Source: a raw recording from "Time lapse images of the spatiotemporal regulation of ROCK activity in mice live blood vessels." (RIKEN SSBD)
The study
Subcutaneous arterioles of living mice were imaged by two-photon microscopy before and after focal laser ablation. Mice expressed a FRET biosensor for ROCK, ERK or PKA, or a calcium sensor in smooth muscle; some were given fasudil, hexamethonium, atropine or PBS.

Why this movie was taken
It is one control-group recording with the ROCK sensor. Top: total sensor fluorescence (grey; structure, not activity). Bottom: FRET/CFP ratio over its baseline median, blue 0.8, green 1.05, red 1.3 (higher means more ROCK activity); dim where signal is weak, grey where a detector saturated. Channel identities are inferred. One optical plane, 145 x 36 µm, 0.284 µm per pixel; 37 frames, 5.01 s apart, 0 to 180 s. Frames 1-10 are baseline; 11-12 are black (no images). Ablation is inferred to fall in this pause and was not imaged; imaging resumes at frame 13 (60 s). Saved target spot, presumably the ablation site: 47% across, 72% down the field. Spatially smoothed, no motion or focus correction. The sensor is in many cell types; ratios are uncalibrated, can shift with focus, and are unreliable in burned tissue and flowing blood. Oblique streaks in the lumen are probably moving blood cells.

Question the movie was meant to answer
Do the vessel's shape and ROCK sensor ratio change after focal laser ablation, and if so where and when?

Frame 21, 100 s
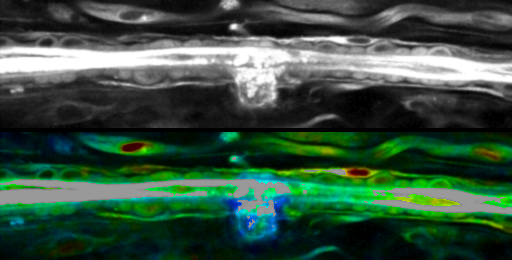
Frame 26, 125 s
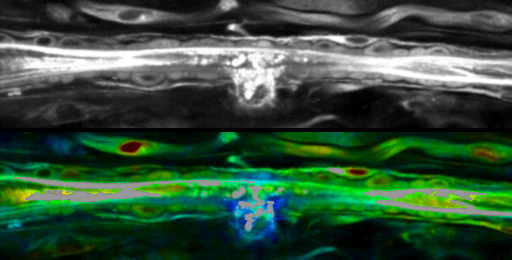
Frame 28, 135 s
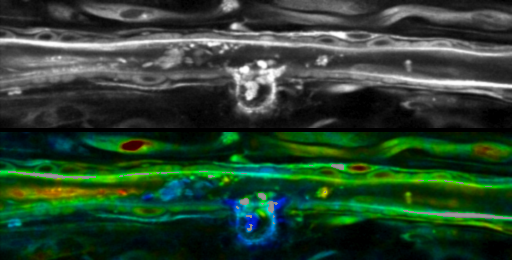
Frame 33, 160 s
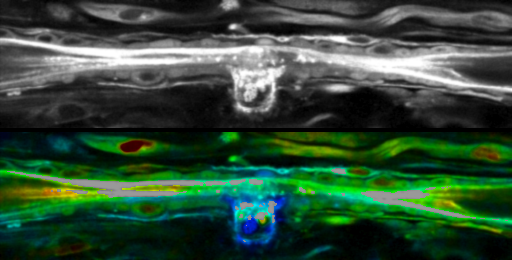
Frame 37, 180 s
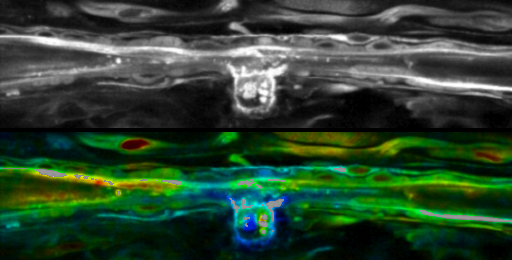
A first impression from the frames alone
The second clamp closes a roughly symmetrical zone around the burn. Seen: the first clamp narrows almost the whole visible vessel, but at 165-170 s the closed zone ends in Y-shaped openings at similar distances on the two sides, about 50 µm by eye from the sheet. Both far ends stay open. Inference: near symmetry suits a signal spreading from the wound, or electrical coupling with limited reach, better than a simple pressure effect, which should differ between upstream and downstream. The shrinking territory could show how far muscle recovers between spasms.

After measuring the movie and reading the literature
Second artery spasm looks symmetrical only briefly
In one of six movies, a laser-burned mouse arteriole closed a second time over about 50 µm on each side of the wound, but the inner left part closed about 10 s before the right, so the brief match in shape does not show a signal spreading evenly from the burn.

The tests that would decide the cause are missing: muscle calcium, flow direction, gap-junction block, and a second example. None can be run on this dataset as opened. What follows rests on one second closure in one of six movies.

When a small artery is burned, its muscle clamps it shut. This arteriole clamped, loosened at 135-140 s and clamped again. The first reader saw the second closed zone end in forks at similar distances from the burn, and inferred a signal spreading from the wound.

The shape is real. At 160-170 s the zone reaches 52-53 µm left and 50-52 µm right of the saved target, or 56-57 and 46-48 µm from the visible scar. By 175 s the match is gone.

Even spread predicts that mirrored positions close together. They do not near the scar: at 25-35 µm the left leads by about two frames, 10 s, for both centres and all three band widths. Further out, at 45-50 µm, there is no consistent lead. Several results go against a simple 'two independent sides' reading. The left closes from inside outwards, as a spreading signal would; the right narrows a little near the scar while the left is closing; release differs by less than a frame; and the first relaxation in this movie was simultaneous. So even spread is not supported, but uneven spread or coupling remains possible.

Pressure is not excluded either: left closure followed by abrupt right closure could reflect loss of flow, and a clump drifting right hints that left is upstream.

The 'shrinking territory' is half supported: the left fork stands where it stood late in the first clamp; only the right is shorter.

Other movies: 0 of 5 repeat the second full closure. First relaxation is one-sided in 3 of 4 measurable ones, so unequal recovery is common in this small set.

Could processing produce this? There is no projection or frame averaging in this movie. But it is one plane without focus correction, smoothed, gamma-adjusted and saturated in the closed zone. That cannot create the sharp right fork, but can shift the left edge, where the wall is blurred before the burn, and its timing. With 5 s frames, a 10 s lead is only two samples.

I favour uneven recurrent contraction (about 50%), with uneven spread next (25%). That muscle contracts actively is inferred. The nearest paper I opened, PMC9481242, shows focal laser constriction spreading 25-75 µm, and widespread constriction on wall damage, so the extent is ordinary. What is left as new is a single, untested side difference in timing near a scar.

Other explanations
1. Signal spreading from the burn, or coupled contraction, with unequal sides: ~25%. For: inner-to-outer closure on the left, similar final extents, some right-side narrowing near the scar at frames 30-32. Against an EVEN spread: mirrored positions at 25-35 µm differ by ~10 s. A one-sided delay would rescue it.
2. Pressure/flow effect, with the left closing and the right then folding or contracting as flow stops: ~15%. For: left first, right in one frame; a blue clump drifts right, centroid ~193 to ~248 px in frames 28-32 (the mask may include scar pixels). Against: far right stays wide; flow direction not established.
3. Focus or tilt sets apparent edges or timing: ~10%, and a likely contributor on the left. For: dim left lower wall, background changes with clamp state. Against: the right fork is sharp and wall cells visibly thicken.

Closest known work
Nearest: PMC9481242 (opened): two-photon optogenetic constriction of mouse pial arterioles, spread ~25 to ~75 µm with rising power; damaging power causes widespread constriction, also in opsin-free mice. Same: focal laser, constriction tens of µm long or wider. Differs: brain, no ROCK sensor; no second closure or left-right timing in the passages read. Left as new: one second closure with a ~10 s side difference near the scar.
PMC6169741 (opened): isolated rat mesenteric arteries; local KCl constriction decays with distance, or spreads at ~3 mm/s when action potentials are enabled. Differs: no wound, much faster.
PMC7431600 (abstract only): connexins and conducted constriction.
PMC11406265 (abstract only): capillary laser injury constricts upstream vessels.
PMC4188025 (abstract only): irregular contractions in 71% of mouse ear arterioles, relevant to spontaneous recontraction.

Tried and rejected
Automatic lumen-gap kymograph: good on the right, fails on the hazy left (zero at open baseline, x<120), so not used for left edges. Background correlation as a focus test: shift clipped at 4 px and tissue deforms, so focus and tissue pull cannot be separated. Brightness timing is a proxy for closure, interpolated between 5 s frames; it detects the visible second closure on both sides. Withdrawn after the check: the claim that the two sides release in a clearly different order. Not possible here: calcium, flow and gap-junction tests, and repeats of a second closure.

